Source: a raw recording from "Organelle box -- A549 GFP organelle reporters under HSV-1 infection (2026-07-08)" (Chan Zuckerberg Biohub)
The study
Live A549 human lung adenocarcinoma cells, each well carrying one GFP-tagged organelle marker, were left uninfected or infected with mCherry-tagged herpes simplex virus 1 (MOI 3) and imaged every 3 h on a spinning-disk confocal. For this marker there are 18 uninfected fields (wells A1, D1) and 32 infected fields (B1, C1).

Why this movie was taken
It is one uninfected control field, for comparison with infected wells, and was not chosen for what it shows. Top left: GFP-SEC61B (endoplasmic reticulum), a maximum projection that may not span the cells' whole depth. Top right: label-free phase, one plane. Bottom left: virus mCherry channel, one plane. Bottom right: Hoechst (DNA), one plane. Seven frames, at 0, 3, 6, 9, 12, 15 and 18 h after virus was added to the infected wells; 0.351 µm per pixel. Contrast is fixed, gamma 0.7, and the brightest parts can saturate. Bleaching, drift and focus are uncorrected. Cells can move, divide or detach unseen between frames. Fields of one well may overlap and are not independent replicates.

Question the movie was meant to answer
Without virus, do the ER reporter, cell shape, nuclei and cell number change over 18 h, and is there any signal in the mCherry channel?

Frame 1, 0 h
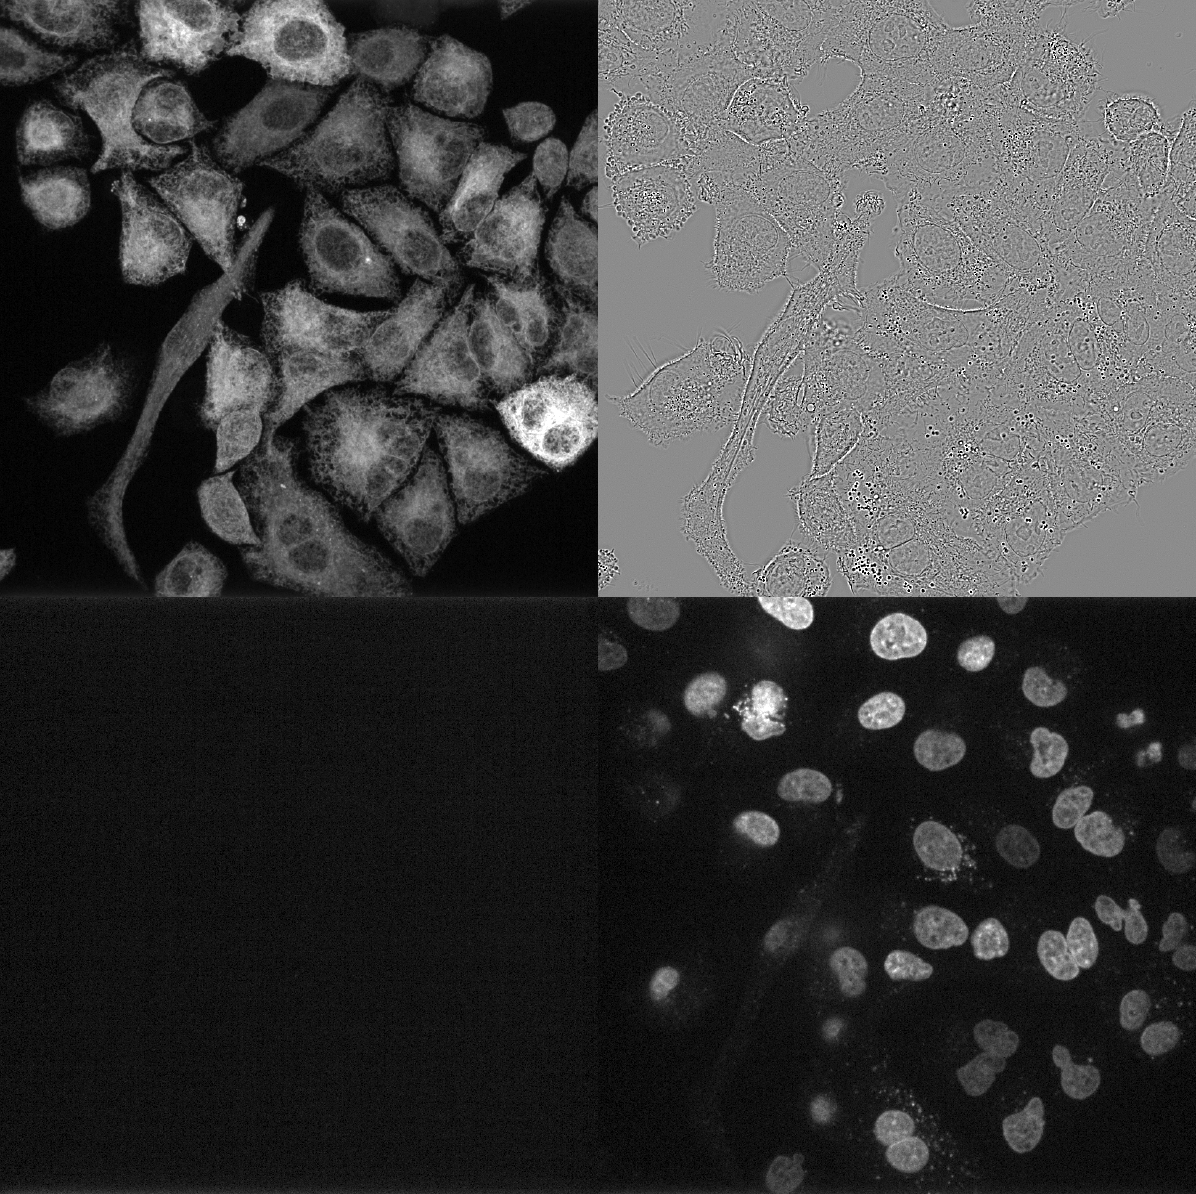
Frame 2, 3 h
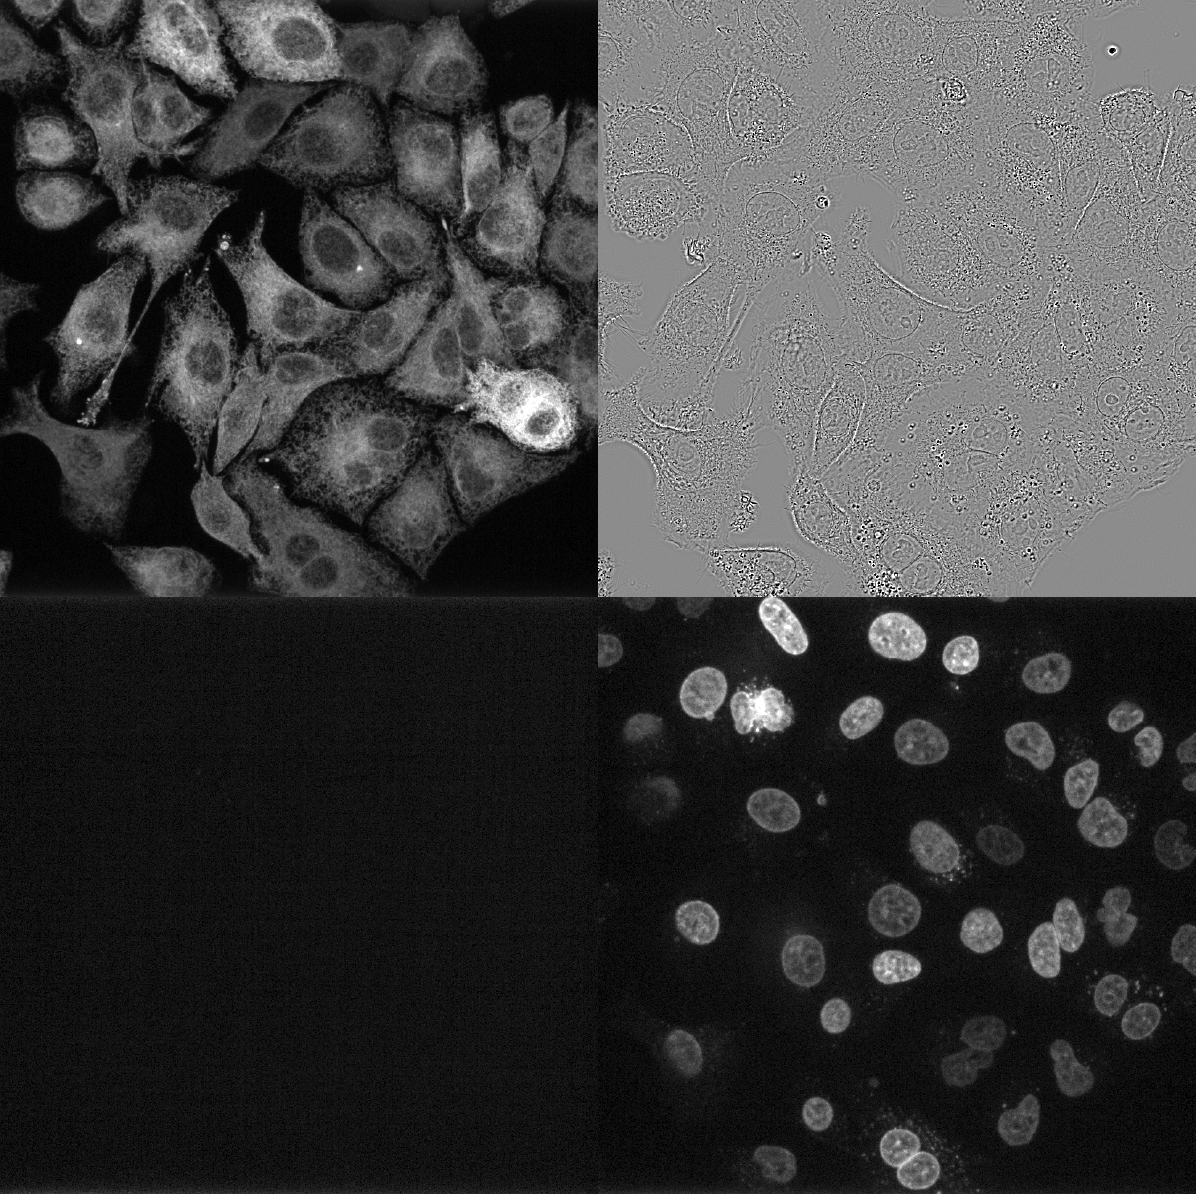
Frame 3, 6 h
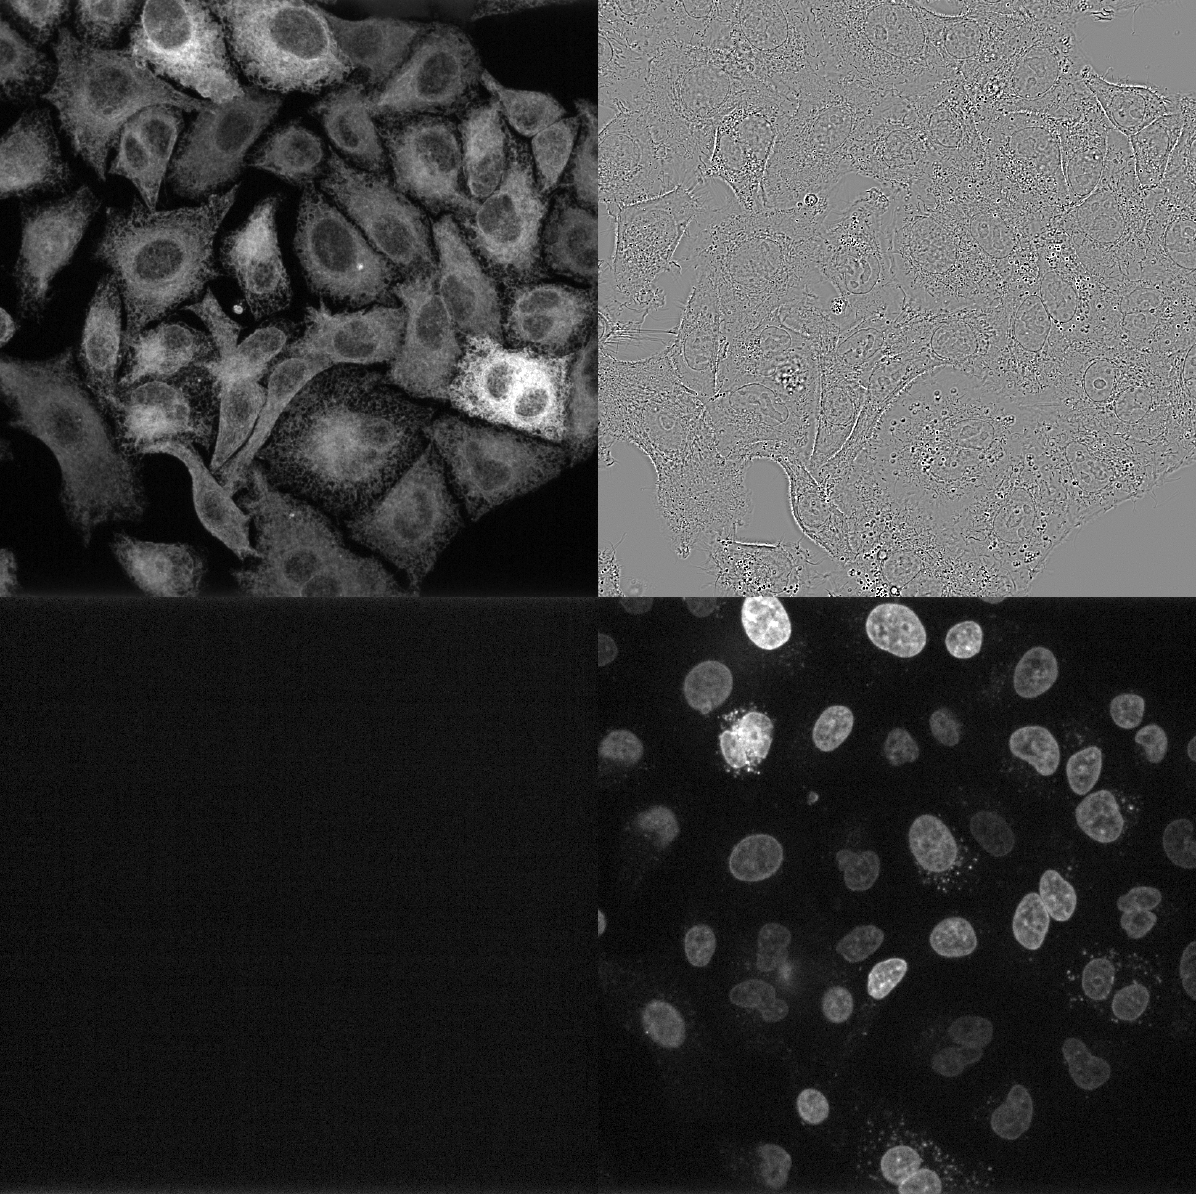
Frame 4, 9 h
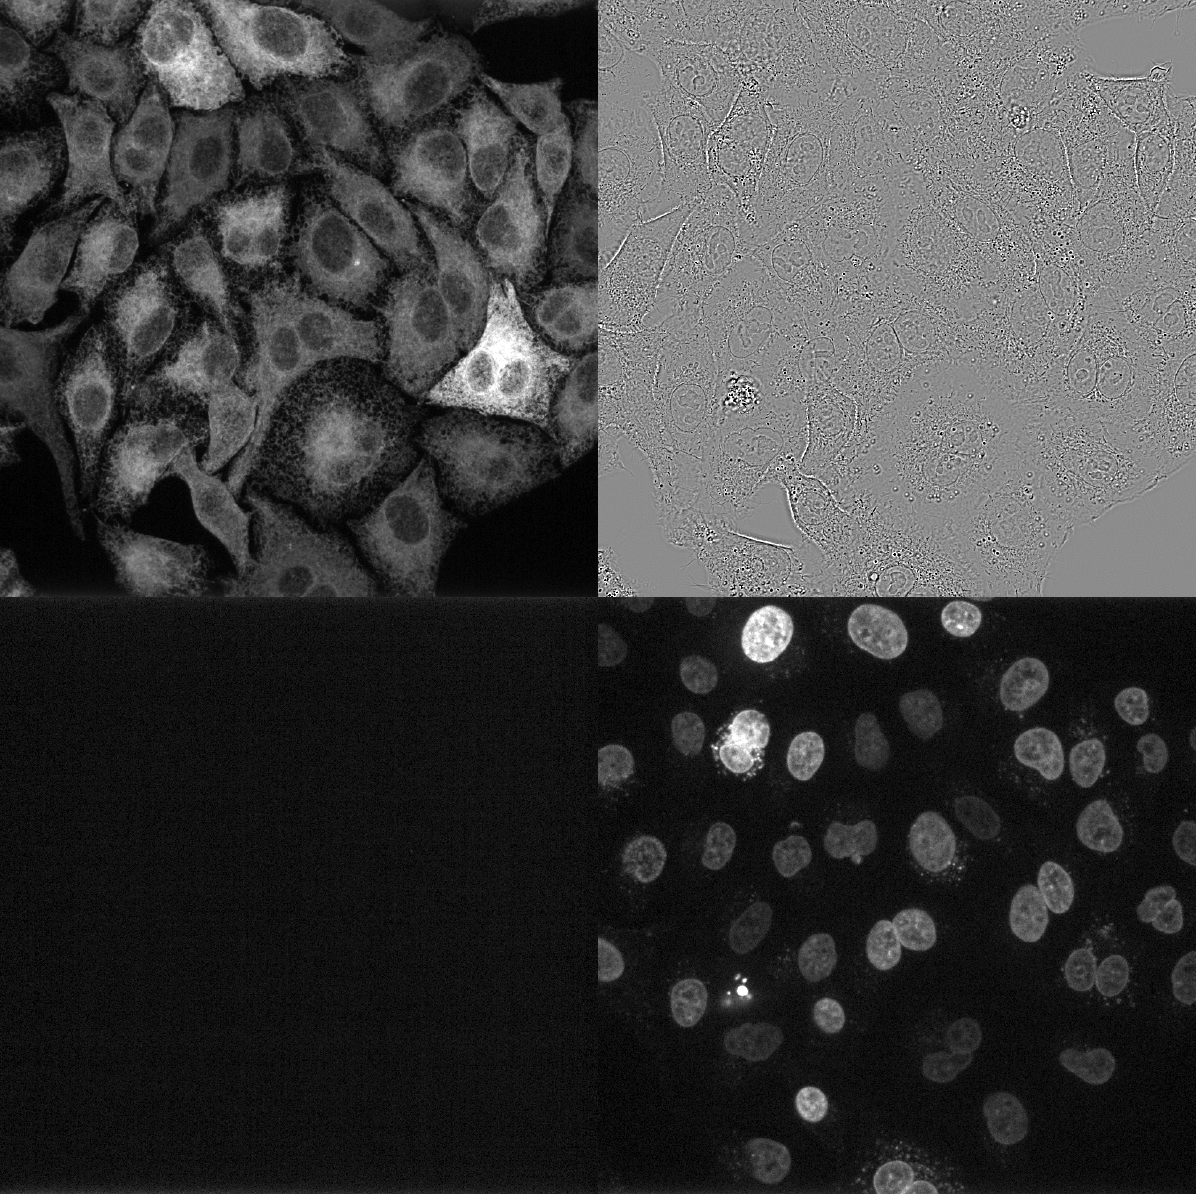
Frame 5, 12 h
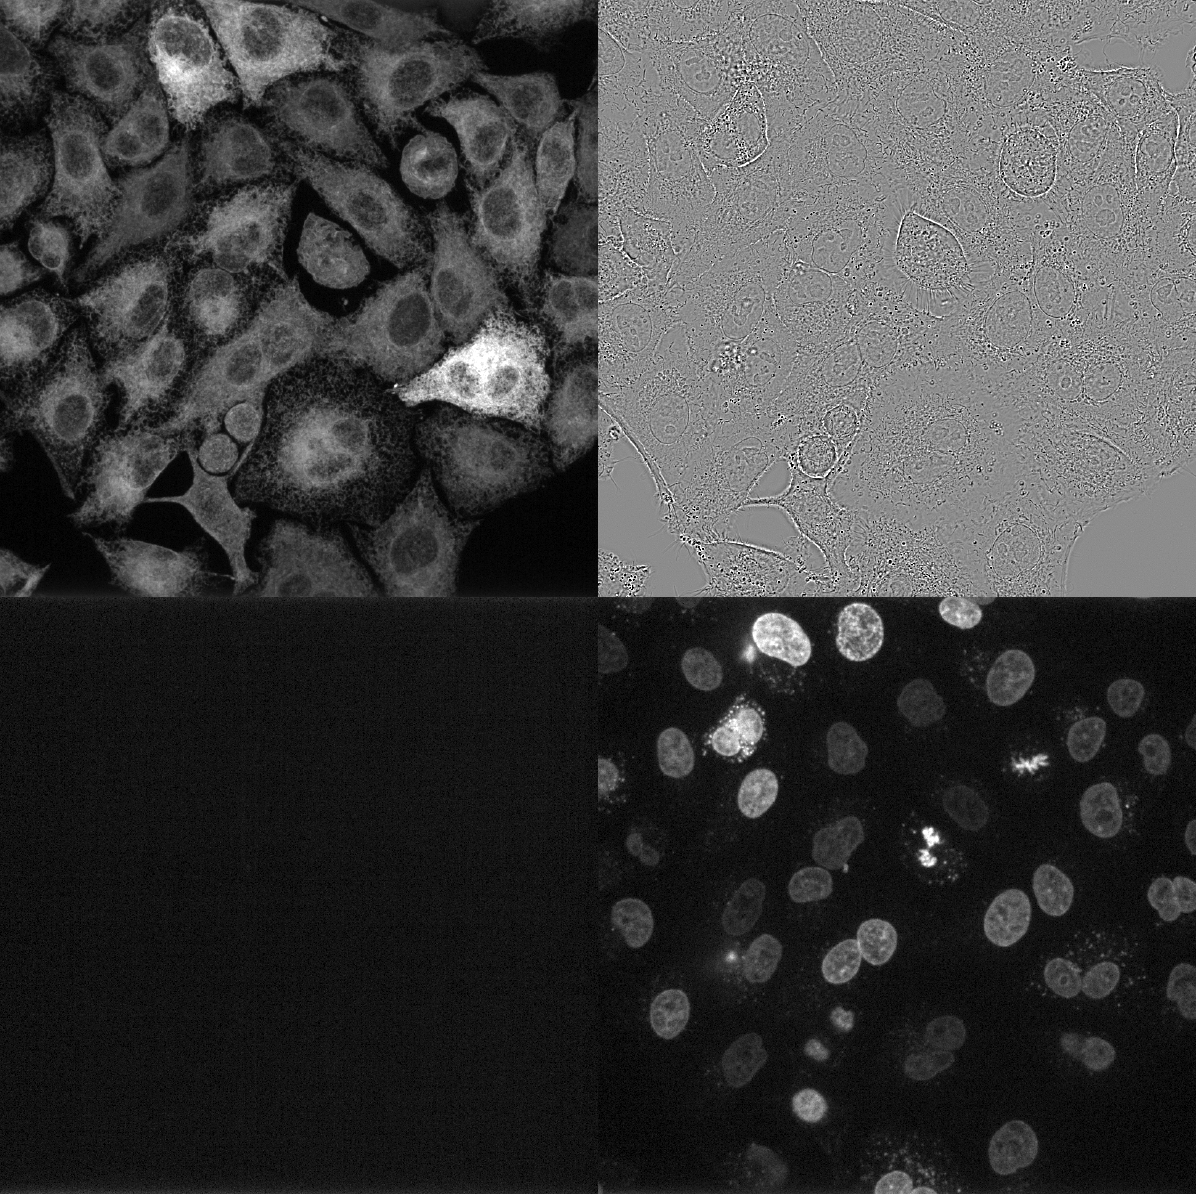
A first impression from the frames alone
Stable cytoplasmic Hoechst specks restricted to a few cells, two of them binucleate. Frames: specks surround the same few nuclei for 18 h while neighbours are clean. Two of the clearest speckled cells are binucleate and do not visibly divide, but a third apparently divides by 15 h with specks still nearby. Inference: Hoechst trapped in lysosomes of large, old cells, clustered mitochondrial DNA, cytoplasmic DNA left after faulty mitosis, or mycoplasma. Restriction to particular cells argues somewhat against a uniform contaminant. If it is cytoplasmic DNA, it could alter innate DNA sensing and thus the response to HSV-1.

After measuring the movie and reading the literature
Ordinary dye-bright granules around some control nuclei
Small dots seen with the DNA dye around some cell nuclei are real and tend to stay with the same cell, once even through a division, but they occur in every field measured and in cells with one nucleus as well as two, and what they are made of was not tested.

What the specks are made of cannot be tested here: no lysosome, mitochondrial-DNA or DNA-sensor label and no unstained cells were imaged.

What is seen is solid but modest. In 7 of 7 main-movie frames, bright specks near nuclei outnumber dark peaks of equal strength, the false-positive estimate (174-235 against 56-91). All five other movies opened show the excess at 0 h, including two infected wells. A nucleus with many specks tends to have many 3 h later in 4 of 4 controls (rho 0.53-0.70, against -0.17 to 0.30 for the third-nearest nucleus). Persistence over 18 h rests on cells followed by eye; automatic linking kept too few nuclei. One cell, the upper-centre one, carried specks into mitosis at 12 h and between its daughters afterwards, although its automatic counts are near the false-positive level in several frames.

The first reader was right that a minority of cells is speckled: 11-34 percentage points of main-movie nuclei above the false-positive rate. It is not only three cells, and the range is graded. A link with two nuclei is suggestive. With 15 binucleate or bilobed cells and 100 others in three fields, net density is higher at two thresholds (p=0.034, 0.027) and not at a third (p=0.15). Heavy speckling was 6 of 15 against 4 of 100 at one threshold and 2 of 15 against 4 of 100 at another. Scoring was not blind, and two of the highest single-nucleus scores are doubtful edge cases. Clear single-nucleus examples remain, so binucleation is not required.

The colour clue is weak but consistent. Across 3886 specks in four control fields the mCherry channel shows a tiny excess, positive in 28 of 28 frames, about nine times that of equally bright spots inside nuclei. Simple bleed-through of DNA-bound Hoechst does not explain it. Yet only 56% of specks are individually above zero, most red granules are not specks, and GFP coincidence is inconsistent. Lysosome-type granules holding dye or residue are my best inference, at about 60%. Published pH data are mixed. DNA in lysosomes and mitochondrial DNA remain open; mycoplasma needs PCR.

Hoechst and mCherry are single planes, so projection did not make this, but clean-looking cells may hold specks out of plane. No paper accompanies the record. Extranuclear Hoechst spots and their ambiguity are already in print (PMC12270630). The use is a caution: in these wells cytoplasmic Hoechst specks exist at 0 h and should not by themselves be scored as viral or cytosolic DNA.

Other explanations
(1) DNA inside lysosomes, self or engulfed: about 15%. For: bright dead fragments in the field; DNA in LC3/LAMP1 compartments is published. Against: no evidence of DNA here. Could coexist with the lead.
(2) Mitochondrial DNA nucleoids: about 14%. For: punctate, cytoplasmic, present through division; live DNA dyes can label them. Against: strong cell-to-cell variation and red excess. One followed cell: median speck is about 0.1-0.2% of the in-plane nuclear signal before division (0.53-1.0 of 418-488), bright for one nucleoid, but dye access differs, so not decisive.
(3) Mycoplasma: about 5%. For: present in all four wells sampled. Against: perinuclear clusters rather than the usual plasma-membrane site. Needs PCR.
(4) Free cytosolic DNA after faulty mitosis: about 4%. For: suggestive binucleate enrichment. Against: clear single-nucleus examples; no faulty mitosis linked to specks.
(5) Noise, display or halo: about 2%. Against: bright-over-dark excess and same-nucleus correlation; halo does add false peaks near bright nuclei.

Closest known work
Nearest: PMC12270630 (opened): Hoechst spots outside nuclei in cultured cells, attributed to cytoplasmic host DNA or mycoplasma. Same appearance and ambiguity; differs in cell lines, membrane co-stain, no tracking. Left as new: only the description in SEC61B-reporter A549 controls, one division followed, and the weak red excess. PMC6413746 (opened): extranuclear DNA with LC3/LAMP1 in old fibroblasts; DNA was immunostained there. PMC4246133 (opened): acid shifts Hoechst 33258 emission (about 22 nm, pH 7 to 4.5; green form detectable at pH 3.0 and below, none at 6.0); only loosely relevant to lysosomal pH. PMC7674423 (opened): Hoechst 33342 is protonatable and fluoresces in membranes; acid lowers that fluorescence, counting against simple acid trapping. PMC11623935 (opened): other weak-base drugs sequestered in HeLa lysosomes; Hoechst not shown in passages read. PMC6143240 (opened): live dyes on mitochondrial nucleoids. PMC11468280 (opened): live Hoechst time-lapse; nothing on cytoplasmic specks in passages found. Lipofuscin papers: openings only.

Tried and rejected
18 h automatic linking: too few nuclei. First nuclear mask swallowed specks near bright nuclei; replaced. In single-nucleus cells (n=80): SEC61B rho 0.17 (p=0.13), nuclear area 0.22 (p=0.053), nuclear Hoechst 0.38 (p=0.0005; may be halo or dye loading). Red signal in single cells: not visible. Late infected frames: detector invalid.
RAW-DATA HANDLING: Hoechst and mCherry are both single planes, so projection cannot create the specks or the red excess; GFP is a projection, so its coincidence with specks may be chance overlap in depth. A single plane hides specks above or below it, so 'clean' cells may not be clean and counts fluctuate. Reduced size can merge specks; gamma, 8-bit grey levels and compression limit a 1% red effect, which exists only as an average over thousands of specks.

